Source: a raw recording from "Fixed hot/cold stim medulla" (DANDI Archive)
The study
The authors image live larval zebrafish while the water flowing past them is warmed and cooled, to ask how medulla neurons represent hot and cold.

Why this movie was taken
It is one of many; optical planes were recorded one after another, each during its own run of the same roughly 18 min temperature sequence. This is plane index 3 of fish 95 (6 days post fertilisation, nac -/-; Elavl3-H2B:GCaMP6s), aimed at the medulla; neighbouring regions may be included. The calcium indicator is in neuronal nuclei: each small spot is a nucleus, brighter when its neuron is active. One grey panel, 171 frames, 0-1068 s, each a 6.3 s average of 15 raw frames, so fast events are blurred; 0.893 µm per pixel. Fixed contrast, light smoothing, no motion or bleaching correction; the focal plane can drift, and the picture may be rotated or mirrored. Approximate temperatures (°C): 24.8 at 0 s; 18.7 by 79 s; 25.1 by 106 s; 30.7 by 161 s; 28.7 by 194 s; 34.1 around 215-226 s; about 32.4 at 245-321 s; 18.4 by 417 s, held to 500 s; about 25 at 543-627 s; about 32 at 655-745 s; 25.5 by 811 s; 18.3 by 924 s, held to 972 s; 28.8 by 1009 s; 25.4 by 1052 s; 29.3 at 1068 s.

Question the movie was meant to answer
Does the brightness of nuclei in this plane change with water temperature, and if so which nuclei, where and when?

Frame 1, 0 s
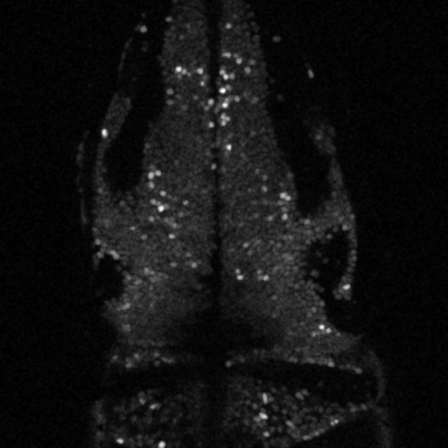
The larval hindbrain is seen here as two packed halves of neuronal nuclei flanking a dark midline. The tapering end is probably the caudal medulla, leading toward the spinal cord. Beyond the broad end, a dark gap, likely neuropil or a boundary without nuclei, separates it from another cell-rich region, perhaps cerebellum or midbrain. The dark lateral spaces could be neuropil or non-neural tissue, since the histone-bound GCaMP6s marks only nuclei.

Trigeminal and other somatosensory neurons are the likely route by which skin temperature reaches the hindbrain, where circuits could turn it into signals for warming, cooling or absolute temperature and feed swimming commands. The ramps and holds ahead can separate these: a change-coding neuron should respond briefly and then adapt, while a level-coding neuron should stay active through a hold. Nuclear calcium lags firing: a nuclear GCaMP3 ran about half as fast as the ordinary form in cultured neurons [PMC4244806]. With 6 s averaging as well, this movie suits sustained responses.

At 24.8 °C, most neurons are dim, and a sparse minority has high nuclear GCaMP signal. These form a paramedian group in the narrow medulla and lateral clusters at similar levels on both sides, with a few more near the broad end. The rough bilateral match suggests shared cell types, but one frame cannot separate ongoing firing from strong indicator expression. Only changes with temperature will tell.

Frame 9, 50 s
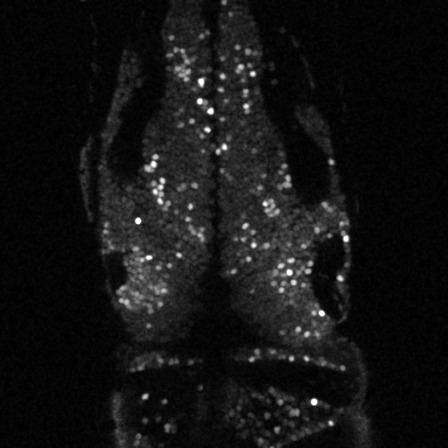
As the water cools from 24.8 °C toward 18.7 °C, hindbrain neurons become more active in matching groups on both sides. The tissue plane shifts until about 19 s, so the 0 s pattern is a poor baseline, but from then on the same nuclei can be followed. The strongest recruitment is in the lateral hindbrain toward the broad end: scattered nuclei rise by about 31 s, and dense bilateral clusters are bright by 44-50 s. Smaller groups nearer the midline and along the lateral margin also brighten, as do many nuclei in the narrow medulla. One lateral nucleus comes into focus by 19 s and stays at the top of the display range, so it has high tonic activity or indicator expression, and any change in it is hidden; it is more useful as a marker of this plane.

The staggered, still-growing rise suggests cold-activated circuits, probably driven by somatosensory input, with slow nuclear calcium adding delay. Swimming-related activity, or a response to the start of imaging, could also contribute. The hold and rewarming must show whether these neurons follow cooling, cold itself or neither.

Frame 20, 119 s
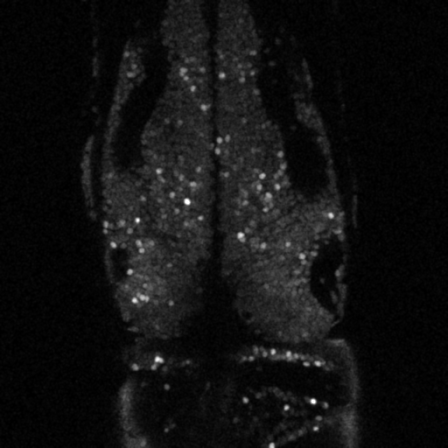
The cold-recruited hindbrain neurons reach their strongest activity as the water nears its coldest point, then largely fall silent on rewarming. By 75 s the bilateral clusters at the broad end, the paired lateral groups and the paramedian medullary nuclei are all brighter than at 50 s. By 107 s, at about 25 °C, the broad-end clusters have nearly sunk into the background, while the lateral groups are dimmer but still visible. This loss is probably real: the tissue shifts focus around 88-94 s, but by 107 s the familiar groups and the steadily bright lateral nucleus are back in view.

This weakens an imaging-onset response and supports cold-linked drive. The broad-end neurons probably stop firing sooner, or receive more phasic input. With no cold hold yet, cooling and cold remain inseparable.

The midline-adjacent row at 88-94 s and the sparse nuclei at 119 s may partly reflect different planes, so they are not evidence of warm-activated neurons.

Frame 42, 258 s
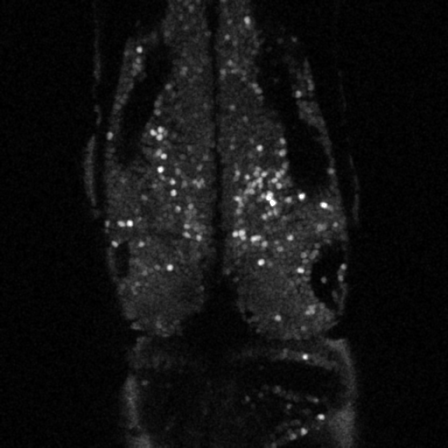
Warming recruits a second hindbrain population, centred between the midline and the lateral spaces rather than in the broad-end clusters that led during cooling. Some of these nuclei are already dimly visible at 119 s. More brighten by 144 s as the water warms, and by 214 s, near 33 °C, many are bright on both sides. The tissue moves in depth as the water warms, so not every nucleus can be matched; in the best-matched pair, 132 and 201 s, the gain is clear on the denser side but not on the other. At 214 and 258 s, several of the same nuclei are bright, now well into the roughly 32 °C hold. This favours sustained warm drive, although slow nuclear calcium could prolong a response to warming.

Two brief shared events ride on this. At 163 s and more strongly at 207 s, many nuclei in this zone and along the lateral margin brighten within one 6 s step, and much of the gain fades in the next. At 207 s the nuclei are also smeared, as if the fish moved, so a swimming or struggling bout is the likely cause.

At 232-239 s, as the water eases down from its peak, groups beside the smaller cavities near the broad end brighten on both sides, and most have faded by 258 s. They may respond to the turn toward cooling, but the tissue makes a short excursion in depth around 239 s, so refocusing could explain the flare.

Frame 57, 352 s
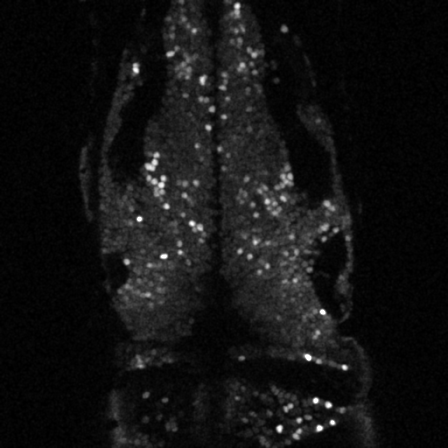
The warm-recruited hindbrain neurons stay active through the roughly 32 °C hold, then begin to lose activity as the water cools. After a small tissue shift between 258 and 276 s, the dense paramedian-to-lateral group on the more active side can be followed to 320 s with only modest fading, which strengthens the case for warm-level coding with partial adaptation. It is dimmer at 339 s and more so at 352 s.

Meanwhile, the opposite group beside the lateral cavity and a few nuclei nearer the midline brighten by 339 s. The tissue has already begun a slow drift, but against the well-matched 320 s view most of this group gains while the warm-recruited group across the midline loses, so a uniform change of focus does not explain it. The water is still near 30 °C, warmer than at the start, so these neurons probably respond to falling temperature rather than absolute cold; swimming-related drive remains possible.

By 352 s the lateral group is brighter still, and many medullary nuclei, including a row along the midline, stand out. The tissue has moved further, so part of this gain may be newly exposed cells. The approaching 18 °C hold will test whether the activity persists.

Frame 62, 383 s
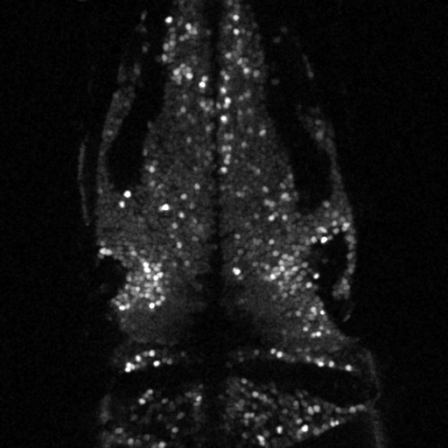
The cooling water now re-engages the dense bilateral clusters at the broad end of the hindbrain, repeating their response to the first cold ramp. They are faint at 352-358 s, with the water near 28 °C, then rise steeply from about 371 to 383 s as it falls through roughly 25-23 °C. Neighbouring bright nuclei stay in place over that last stretch, so the gain is mostly neuronal. Engaging well after cooling began favours a cold threshold over simple sensitivity to falling temperature, although slow calcium build-up or integration could also delay it.

The groups beside the lateral cavities, active since 339 s, fade by 371 s while cooling continues. This fits a transient cooling response that adapts, but tissue movement between about 358 and 371 s probably removed some of these cells from focus.

A row beside the midline brightens from 377 to 383 s in a stable plane. A cold contribution is plausible, as at 88-94 s, but the row was about as bright at 6-13 s in 24.6 °C water with the same anatomy in view, so at this point its activity is not distinctively cold-driven.

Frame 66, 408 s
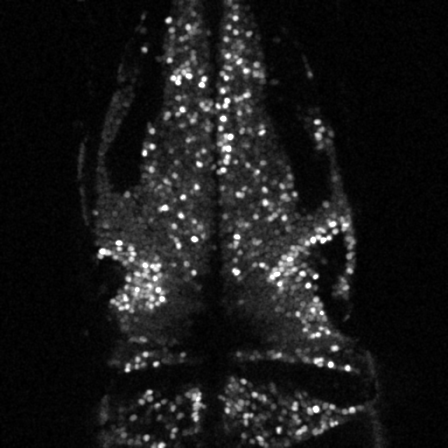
As the water cools from roughly 23 to 20 °C, activity spreads from the broad-end clusters into most of the hindbrain in view. Those clusters, which had risen steeply, gain about another third. Elsewhere nuclei on both sides brighten in a staggered sequence: a near-mirror pair flanking the midline rises by 390-396 s, the midline row strengthens by more than half, and many medullary nuclei join by 402-408 s. Rows of nuclei lining both smaller cavities near the broad end light up step by step while holding their positions, so they too are probably recruited neurons. Many cells beyond the gap also brighten, so the response is not confined to the hindbrain.

This order suggests neurons with different cold thresholds, or slower integration downstream of the broad-end clusters; accumulating nuclear calcium and swimming-related drive could also contribute. The rise builds over several frames rather than in one jump, which suits graded cold drive better than a single bout.

The response is not a uniform brightening. Two bright nuclei beside one lateral cavity fade progressively to near background while others nearby gain, perhaps because they adapt during cooling. Most landmarks hold position, so focus explains little of the recruitment. The ramp is still falling, so only the approaching 18 °C hold can separate cold level from cooling.

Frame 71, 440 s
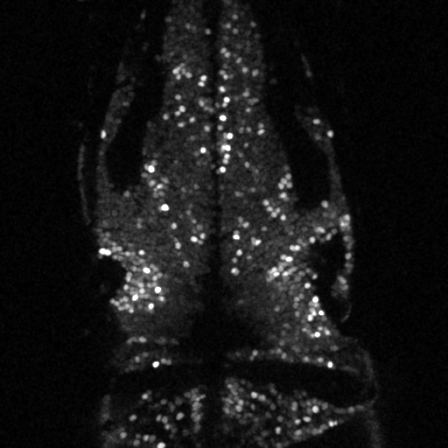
As the water reaches about 18.4 °C and the hold begins, much of the cold-recruited hindbrain activity subsides. Activity remains widespread at 415 s, but from 421 s many scattered medullary nuclei fade, and by 440 s the narrow medulla is much sparser. Stable landmarks argue against a large focus change, so these neurons probably respond mainly to cooling or adapt quickly to cold, with slow nuclear calcium stretching the decline. Reduced swimming drive could contribute.

Other neurons persist: the midline row stays bright, and the broad-end clusters dim unevenly but remain active. This favours some cold-level coding, although 23 s of hold cannot exclude slow adaptation.

Small groups on the inner edges of both lateral cavities instead brighten from about 421-427 s and remain bright at 440 s. Their late bilateral rise may reflect a delayed response to cold or to the end of cooling. If they include the earlier cooling-responsive cells, falling temperature alone cannot explain their activity.

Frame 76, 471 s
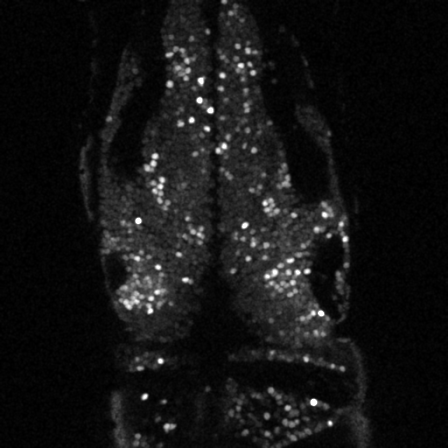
The cold-recruited broad-end clusters stay active on both sides about 54 s into the 18.4 °C hold. Individual nuclei change, but each cluster remains dense, favouring sustained cold-level coding by the population, perhaps with partial adaptation. Slow nuclear calcium alone is unlikely to carry the signal this long without continued firing.

The groups on the inner edges of both lateral cavities also persist, and the one on the denser side shows more bright nuclei by 465 s. Their activity has outlasted the end of cooling by tens of seconds, so a brief response to that transition is less likely than slow recruitment by prolonged cold.

The midline row dims progressively from 446 s and is mostly gone by 465 s, while other paramedian nuclei in the medulla brighten. The tissue is slowly drifting through focus, shown by cells vanishing from one half of the region beyond the gap, so neither change can be assigned to neural activity. The row's earlier persistence therefore remains weak evidence for level coding.

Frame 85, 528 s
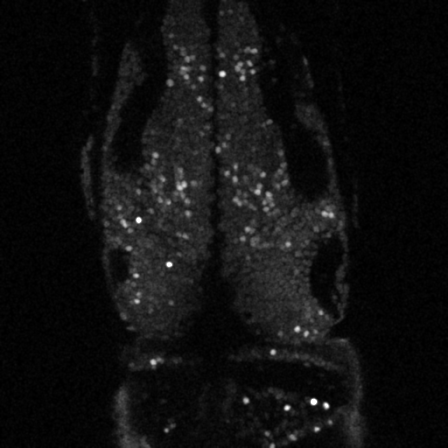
The cold-recruited broad-end clusters shut down as rewarming begins. They stay bright with modest fading through the 18.4 °C hold, dim clearly by 509-515 s and are almost silent by 528 s. Landmarks are steady to 515 s, so this early loss is neuronal; a slight focus change may exaggerate the 528 s drop. Activity lasting throughout the hold supports cold-level coding, but these cells go quiet with the water probably near 21-23 °C, at or below the temperature at which they engaged during cooling. Warming therefore probably suppresses them, or cuts their sensory drive. Slow nuclear calcium decay means firing fell even earlier.

A group between the midline and lateral cavity brightens from 509 s on one side, and a similar group appears opposite by 528 s. These neurons sit where warming recruited cells before, yet the water is still cooler than at the start, so rising temperature, not absolute warmth, probably drives them. Groups on the cavities' inner edges outlast the broad-end clusters, fading mainly by 528 s.

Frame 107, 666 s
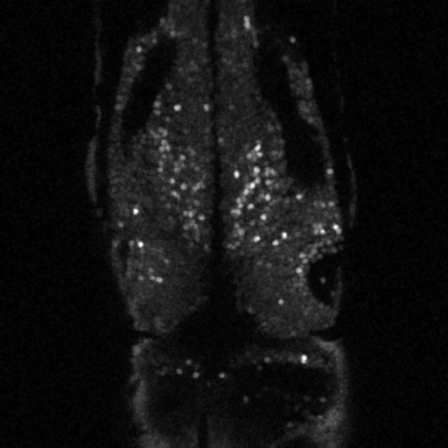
Strong warming recruits a broad bilateral hindbrain population that stayed mostly quiet at 25 °C. The tissue changes depth as the water temperature changes, so like must be compared with like: 553, 572 and 666 s show matching anatomy, as do 528, 597, 622 and 641 s. Against 572 s, most nuclei between the midline and lateral cavities are brighter at 666 s, by roughly 1.7 times on both sides, about 10 s into the 32 °C hold. This is probably neuronal recruitment. At 641-647 s, with the water already at 29-30 °C, no comparable surge is visible, and those nuclei are no brighter than in the same plane at 119-126 s, which suggests a warm threshold or lag.

Part of the rewarming-activated group seen at 528 s fades by 597 s during the 25 °C hold, supporting a transient response to rising temperature, while some nuclei near one cavity persist to 641 s. Most of the broad-end cells stay quiet, consistent with cold drive. A sparse group beside the smaller cavity on one side is the exception: it is active in the 25 °C hold at 572-584 s and mostly dimmer in the same planes at 653-666 s. The narrow-medulla nuclei come and go with depth, so they cannot be read as temperature responses here.

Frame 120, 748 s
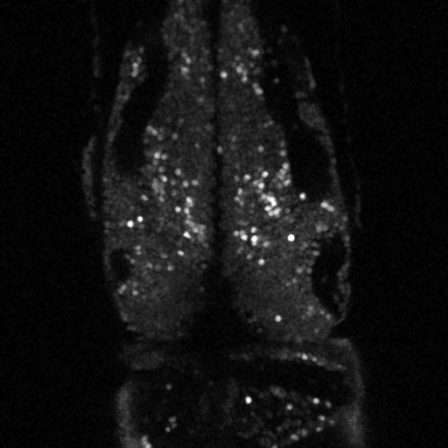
Warm-recruited hindbrain neurons stay active on both sides through most of the roughly 32 °C hold, which strengthens the case that this population carries warm level as well as warming. Between the midline and lateral cavities, many nuclei dim modestly from 666 to 678-691 s at a matching depth, suggesting partial adaptation. From 704 s the tissue drifts to another depth, so the apparent rebound and the reappearing narrow-medulla nuclei cannot be read as new activity. Bright bilateral groups are present there at 722-748 s, about 70-90 s into the hold, longer than slow nuclear calcium alone should sustain.

A group beside the smaller cavity near the broad end brightens on one side by 678 s, before the drift, so it is probably recruited late by sustained heat or by swimming. Its loss after 704 s may be the depth change.

At 735-748 s, some paramedian nuclei brighten while their neighbours stay steady. Cooling has barely begun, so this is not yet a cooling response.

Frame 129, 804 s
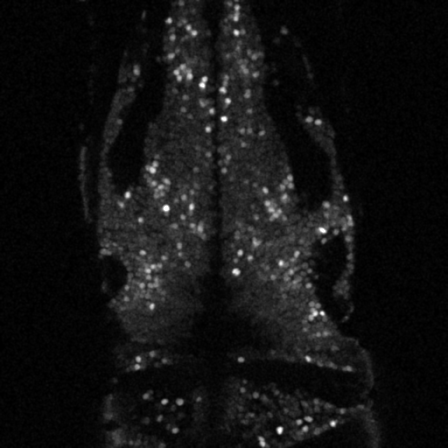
As the water cools from about 32 to 26 °C, hindbrain activity shifts from the warm-recruited population to cooling-linked groups. A brief shared event interrupts it: at 766 s, most nuclei between the midline and lateral cavities on one side, with fewer on the other and some along the lateral margin, brighten within one 6 s step and drop by 773 s. It resembles the 163 and 207 s events, so swimming or arousal is the likely cause.

The tissue changes depth between 754 and 779 s, so the safest comparison is 779-792 s, when landmarks hold still. There, nuclei between the midline and lateral cavities fade modestly, consistent with losing warm drive. Groups on the inner edges of both larger cavities are bright, then dim by 804 s, much as they did early in the previous cooling ramp; this recurrence supports a transient cooling response, but the tissue passes through the same sequence of depths in both ramps, so refocusing could produce part of the match.

The broad-end clusters come back into view on both sides from 785-792 s. They are only about as bright as in the same plane at 19-25 s, before strong cooling, so this is mostly the depth change rather than activity, and a cold threshold near 24 °C still stands. The midline and medullary nuclei also emerge with the depth change, so their recruitment is uncertain.

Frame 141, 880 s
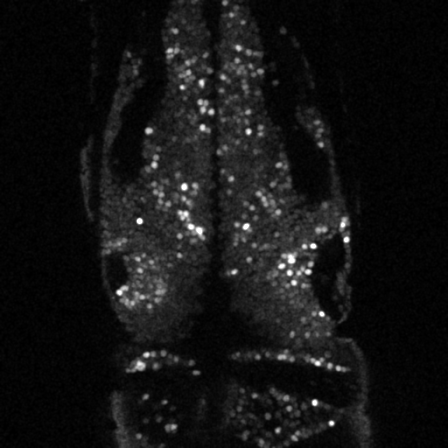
Cooling below 24 °C now drives the broad-end clusters, after a long quiet stretch near 25 °C. They dim unevenly around 829-842 s, with the water almost steady at 25 °C, then rise from 867 s and surge by 880 s, at about 23 °C, most strongly beside the larger cavity near the broad end. Many of the same nuclei keep their positions over that last step, so the surge is probably neuronal. During the lull they are about as dim as in the same plane at 25 s, and much dimmer than at 377 s, when faster cooling had just reached 24 °C. A cold threshold near 24 °C fits all three ramps, with cooling speed perhaps adding to the response.

The inner-edge groups of the larger cavities are now clearly down: at 842-854 s, with the anatomy of 785-792 s back in view, nearly all of these nuclei on one side and most on the other are dimmer. Their burst of activity early in each ramp was therefore a transient response to fast cooling, not simply a change of plane.

An oblique paramedian row brightens on one side from 829 to 854 s and is brightest at 880 s, suggesting added cold recruitment. Elsewhere, gradual nucleus-for-nucleus exchange, such as a lateral nucleus emerging as a previously bright one vanishes, marks focal drift, so gains among medullary nuclei and beyond the gap stay uncertain.

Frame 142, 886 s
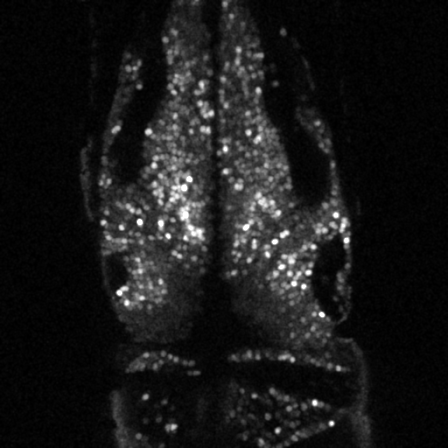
A large part of the hindbrain fires almost at once as the water cools through roughly 22 °C. Within one 6 s step, many previously dim nuclei brighten on both sides, from the narrow medulla to the broad end, most densely between the midline and lateral cavities, where most of the nuclei in view at least gain 40% and many double. The inner-edge groups and cells along the lateral margins join in. Familiar bright nuclei hold position, and the region beyond the gap changes little apart from modest dimming along its edge, so neither a global gain in signal nor simple refocusing explains the surge.

Temperature is falling smoothly, so such an abrupt, shared onset more likely reflects a struggling or swimming bout, or an arousal signal. Free larvae swim in bouts separated by only a second or two [PMC8456632], so an event this rare would have to be something stronger than routine swimming. It is the largest of a series: smaller one-step events came at 163, 207 and 766 s, in water of 30-32 °C, so cold is not needed to trigger them. Brief tissue movement during the average could add some cells.

The broad-end clusters, already active, change less, which separates their slower cold drive from this event. The 402-408 s spread differs: it built up over several frames in water 2-3 °C colder, so graded cold drive remains the better reading there.

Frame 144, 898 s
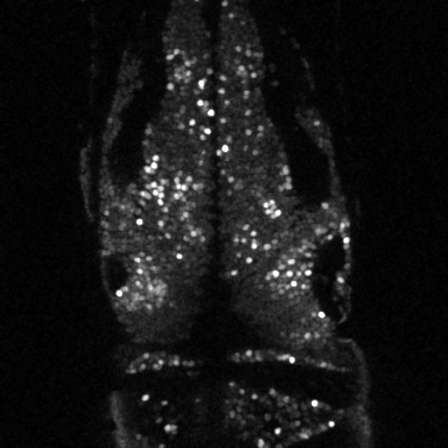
The shared hindbrain burst ends within about 12 s, although the water is still cooling toward 21 °C. Most nuclei recruited at 886 s, including those along the lateral margins, drop sharply by 892 s and further by 898 s. This fits a brief swimming or arousal event followed by calcium decay, though slight refocusing could sharpen the loss. The broad-end clusters mostly stay active, consistent with their separate, sustained cold drive.

As the burst fades, selected groups keep their activity. Nuclei on the inner edges of both larger cavities, which rose with the burst, do not fall with it: those on one side brighten further at 892-898 s and those on the other hold steady. Several cells near the midline also strengthen. A similar succession, widespread activity and then prominent inner-edge groups, occurred at 415-427 s. Here it precedes the end of cooling, so that transition is not needed to recruit them. They may be released from inhibition or hold a post-movement state, with cold also contributing. The 421-440 s fade may include the end of a motor event too, but it followed a slow build-up and took longer, so adaptation as cooling ended remains at least as likely.

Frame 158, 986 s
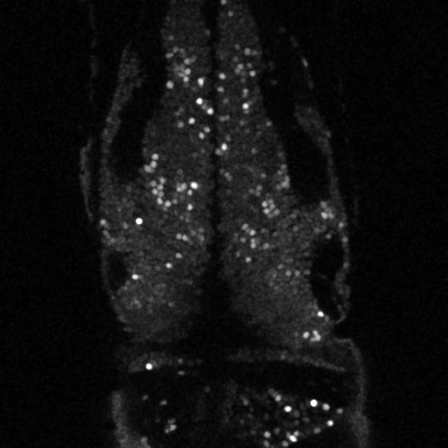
Rewarming again shuts down the cold-recruited hindbrain neurons. The tissue sits at another depth around 930-942 s, so the fair comparison is among 898-911, 955-974 and 986 s, where landmarks match. Both broad-end clusters stay dense to 911 s, are weaker by 955-974 s in the 18.1 °C hold, and are almost silent at 986 s, about 14 s after warming begins, with the water probably near 21 °C. In the same plane at 44 s, with the water cooling through about 23 °C, nearly all of these nuclei were brighter. This suggests partial adaptation to steady cold, then active suppression or lost sensory drive on warming, as at 509-528 s. The steadily bright lateral nucleus holds, arguing against general signal loss.

The inner-edge groups stay bright through the hold and dim only by 986 s. They outlast the 886 s burst by nearly 90 s, so my post-movement explanation alone now looks weak; sustained cold drive is more likely.

Between the midline and one lateral cavity, a few nuclei that faded after the burst brighten by 986 s, where warming recruited cells before, possibly an early response to rising temperature.

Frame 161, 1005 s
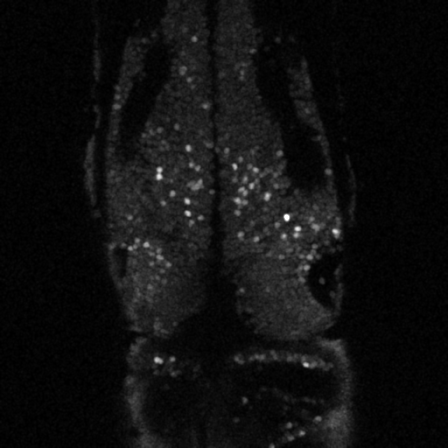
Rapid rewarming from about 21 to 27 °C has silenced the cold-recruited neurons but does not yet visibly recruit the warm-responsive population. The tissue drifts in depth throughout, and the 999-1005 s step is one of the larger shifts, so most of this changeover is a change of cells in view. The steadily bright lateral nucleus is lost by 999 s, and the narrow-medulla neurons fade together as cells beyond the gap disappear, so their loss is not evidence of suppression by warming.

The fair comparison is with the 25 °C period that showed the same anatomy: 534 s for 999 s, and 540-584 s for 1005 s. Against it, the nuclei between the midline and lateral cavities are no brighter on either side. Two nuclei lateral to the paramedian group on the denser side do stand out at 1005 s, but they may only have come into focus. A warm threshold above about 28 °C, or a lag of some seconds, would explain why the group stays quiet, as it did at 641 s.

By 1005 s, nuclei beside both smaller cavities near the broad end are visible, but no brighter than at 540 s, so this is not evidence of heat drive. The broad-end clusters show no rebound.

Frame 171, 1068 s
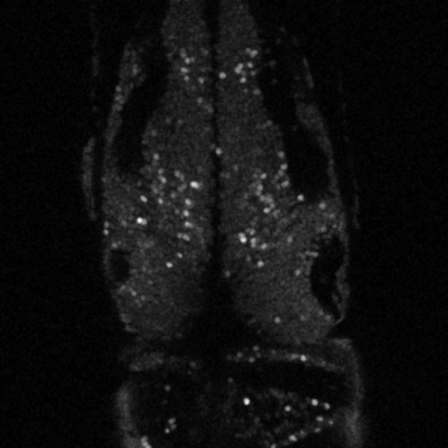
Nuclei beside both smaller cavities near the broad end become modestly more active just after the water turns from about 29 °C toward 25 °C. The clearest comparison is 1018-1024 s, when landmarks match: nuclei lining one cavity and a small group beside the other brighten, as do lateral nuclei nearby. They may respond to the turn toward cooling, or lag behind the preceding rapid warming; the flare at 232-239 s also followed such a turn, though in a shifting plane.

The tissue then drifts through several depths. A finely packed group at the broad end shows at 1049 s near the 25.4 °C trough and dims by 1055 s as rewarming starts. On one side these nuclei are brighter than in the same plane at 578 s, in steady 25 °C water; on the other they are not. This could be a weak one-sided re-engagement of cooling-linked cells, but the 1055 s loss coincides with a change of plane.

By 1068 s, near 29 °C, bilateral groups are visible between the midline and lateral cavities, but on balance they are little brighter than in the same plane at about 25 °C (113 and 616 s), and on one side only about half as bright as near 31 °C at 754 s. Warm recruitment has therefore not clearly returned within 16 s of rewarming, again pointing to a high threshold or a lag. The broad-end clusters are silent.

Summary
Temperature input, probably from skin sensory neurons, drives separable hindbrain populations on both sides. The tissue moves in depth with each temperature swing, so the firm results are those that hold when the same anatomy is compared at different temperatures.

- Cooling and cold: Dense broad-end clusters brighten by 44-50 s, 371-383 s and 867-880 s, each time near or below 24 °C, and are two to four times brighter in the cold than in the same plane at 25 °C. They largely persist through the 417-500 s hold, adapt in the second cold hold, and are nearly silent at 528 and 986 s, soon after rewarming begins. By 408-440 s the midline row, rows lining the smaller cavities and cells beyond the gap join.
- Inner edges of the larger cavities: These groups are active early in fast cooling (339-352 s, 779-792 s), quiet in the same plane at 842-854 s near 25 °C, then active in the cold holds, outlasting the clusters into rewarming.
- Warming and warmth: Nuclei between midline and cavities are roughly 1.3 to 2 times brighter near 31-33 °C than in the same planes at 25 °C, and stay so through both hot holds with modest fading.
- Brief shared bursts: Many neurons brighten within one 6 s step at 886 s, and fewer at 163, 207 and 766 s. These are probably swimming, struggling or arousal events.

Together these suggest mixed coding of level, change and behavioural state. Slow nuclear calcium delays every apparent onset and offset.

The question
Yes, for several groups. It is clearest for the broad-end clusters: matched views at 25 s and 465 s, 107 s and 471 s, and 842 s and 75 s all show most nuclei brighter in the cold. They persist at 471 s, so falling temperature alone does not explain them. Cold recruitment also holds, in matched views, for the midline row and many cells beyond the gap (829 s versus 440 s), although the row was moderately bright at 6 s too. Two other planes of this fish also brighten overall at the end of cooling ramps.

Warm recruitment between midline and cavities is supported on both sides (609 versus 258 s; 622 versus 320 s; 572 versus 666 s). It is absent at 641-647, 1005 and 1068 s, at 27-30 °C during warming, so it has a threshold near 30 °C or a lag. A smaller response to rising temperature appears in the same zone at 515-528 and 986 s.

Narrow-medulla nuclei remain mixed: many come and go with depth. With one fish and plane followed in detail, no constant-temperature control and no swimming record, temperature cannot be fully separated from behaviour.

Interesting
1. Broad-end neurons depend on temperature history: in the same plane they are active near 23 °C while cooling (44 s) but almost silent near 21 °C on rewarming (986 s). Warming may inhibit them or remove sensory drive, and adaptation during the preceding hold probably contributes. I am fairly confident of the asymmetry, less so of its cause. Test with stepped holds approached from both directions, and by blocking inhibition.

2. The 886 s burst arose abruptly during smooth cooling, but smaller bursts came in hot water, and another plane of this fish shows a similar burst near 572 s in steady 25 °C water. Cold is therefore not required. Smearing of nuclei in some bursts suggests movement; a motor origin is likely but not recorded. The slower 383-415 s spread is probably a different, cold-driven process. Test with tail-nerve recording and faster imaging across repeated ramps.

3. Inner-edge groups respond twice: transiently to fast cooling from hot water, then persistently in cold, where they hold their activity as widespread activity fades (415-427 s, 892-898 s). They may combine a rate signal with a cold-level or post-movement state. I am moderately sure of the pattern, unsure of its meaning. Test by volumetric imaging registered to an atlas, comparing slow and fast cooling and trials with and without bouts, then silencing these cells.

